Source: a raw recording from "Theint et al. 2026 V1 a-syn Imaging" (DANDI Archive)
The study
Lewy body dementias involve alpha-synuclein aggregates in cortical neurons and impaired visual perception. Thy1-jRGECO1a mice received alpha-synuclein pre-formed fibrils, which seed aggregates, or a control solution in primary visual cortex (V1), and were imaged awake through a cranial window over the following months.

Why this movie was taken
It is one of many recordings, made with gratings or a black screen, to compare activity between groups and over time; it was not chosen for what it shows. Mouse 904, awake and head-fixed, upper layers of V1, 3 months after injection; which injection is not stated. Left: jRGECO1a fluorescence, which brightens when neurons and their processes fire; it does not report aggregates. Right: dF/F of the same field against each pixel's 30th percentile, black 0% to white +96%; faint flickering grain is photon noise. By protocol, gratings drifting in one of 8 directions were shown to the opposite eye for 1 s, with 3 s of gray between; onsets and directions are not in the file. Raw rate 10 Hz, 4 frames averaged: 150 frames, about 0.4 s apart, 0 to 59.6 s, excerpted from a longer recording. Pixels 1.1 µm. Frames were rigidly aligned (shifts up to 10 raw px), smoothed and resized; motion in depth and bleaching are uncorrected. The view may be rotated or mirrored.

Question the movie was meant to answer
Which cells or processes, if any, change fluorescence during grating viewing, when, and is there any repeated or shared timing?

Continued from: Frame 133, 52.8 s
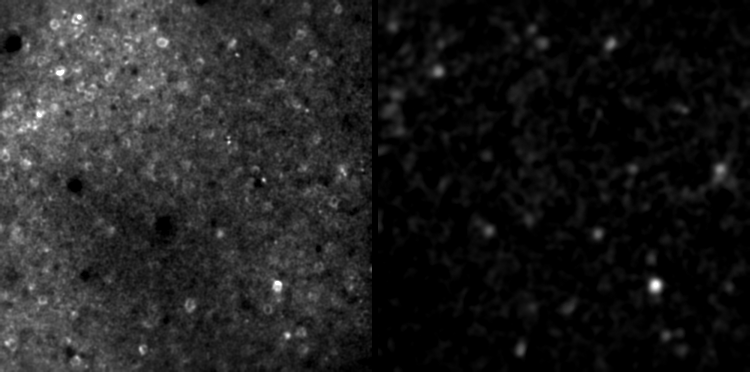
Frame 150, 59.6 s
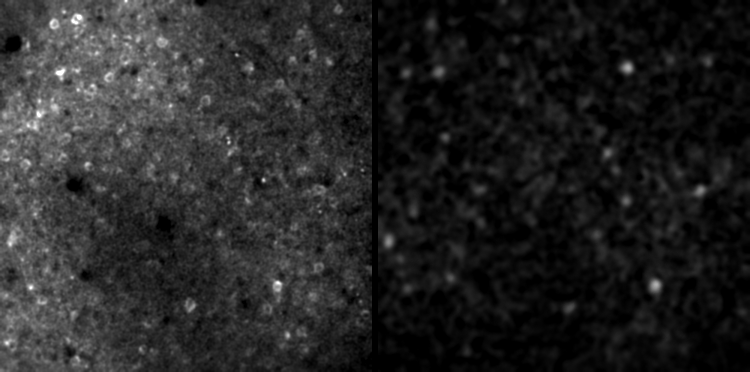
The network is almost silent from 53.2 to 54.4 s, recruits about ten somata at 54.8 s and fifteen by 55.6 s, stays active to 57.2 s, goes dark at 57.6 to 58.4 s, and recruits again from 58.8 s. At least two of the same cells are bright near 55.2 and 59.2 to 59.6 s, about 4 s apart. One, the strong soma of 52.8 s, keeps a ring while quieter, which supports renewed spiking. It also peaks twice within the wave, at 55.6 and 56.8 s, too close for two gratings.

During the first silence only a crescent at one edge of a lower soma's ring lights, at 53.6 to 54.4 s, whereas the whole ring lights at 55.6 s. The crescent is probably a second, overlapping cell or process, not the same neuron firing twice. As the wave ends, another soma with a persistent ring bursts at 57.6 to 58.0 s, as it did at 18.4 and 30.0 s while others were quiet, so a few neurons may prefer the lulls.

The two silences share similar sharp rings, so repeated movement to one depth may contribute. Recruitment at 50.8, 54.8 and 58.8 s nonetheless keeps the 4 s spacing of the grating cycle. The minute thus shows sparse, changing recruitment paced at about 4 s, which fits visual drive without proving it.

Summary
Upper-layer V1 neurons fire in sparse, changing groups that rise and fall together about every 4 s for the whole minute. Spikes let calcium in, jRGECO1a brightens, and clearance halves it in roughly 0.11 to 0.18 s in anaesthetised Thy1-jRGECO1a mice (PMC6181368), so a short burst can mostly vanish in one frame. Recruitment begins near 10.8, 14.8, 18.8, 23.2, 27.6, 32.0, 35.6, 39.6, 43.2, 46.8, 50.8, 54.8 and 58.8 s. Across cycles, about nine cells are active at the height of a wave and about three in the lull. Most waves have partly different members, and cells within a wave peak at different times, so recruitment is staggered.

Neuropil, the mesh of dendrites and axons, falls with the lulls, deeply so from 20.8 s onward and most of all at 31.2 and 39.2 s. Many rings stay visible then, so reduced shared input is plausible. Slight movement in depth recurs too and probably contributes. The strongest evidence of firing is brightening in somata whose rings persist, as at 14.8 and 46.8 s.

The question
Largely yes for timing, no for tuning. Scattered somata, and less certainly neuropil and a few thin processes, change fluorescence throughout. The number of active cells has its strongest fast rhythm at 4.0 s, stronger than expected by chance (about 2 in 1000), and it remains when only cells with rings visible in the lulls are counted. The same mouse shows it while viewing gratings a month earlier but not before a black screen a month later, which supports grating drive. Two other grating-viewing mice show no clear 4 s peak, so it is not universal. Against a perfect clock, waves near 32 s are weak and the 44.4 s silence comes early. Without onsets or directions, the movie cannot say whether gratings excite or suppress at a given phase, exclude movement locked to the stimulus, or test direction preference. It also says nothing about alpha-synuclein's effect.

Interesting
1. A few neurons seem to fire in the lulls. One soma with a persistent ring bursts at 18.4, 30.0 and 57.6 to 58.0 s while most others are silent. It could respond to a different part of the stimulus cycle, such as grating offset, or burst spontaneously. Low to moderate confidence, since it was picked from many cells. Test with stimulus timestamps and longer recordings.

2. Activity lasts about 2.8 s of each cycle and quiet about 1.2 s, although a grating lasts only 1 s. Firing may continue into the gray screen, as onset and offset responses, or gratings may briefly suppress the network. Sure of the durations, unsure of the cause. Test with onsets, varied grating lengths, running and pupil tracking, and a calcium-insensitive label to measure movement.

3. Compact specks, including one beside a vessel, stay bright from 0 to 59.6 s with little dF/F. They could be lysosomal indicator, autofluorescent lipofuscin or a perivascular macrophage. Confident that they are stable, unsure of identity. Test with spectral imaging, uninjected and indicator-negative mice, and LAMP1 or CD206 staining.

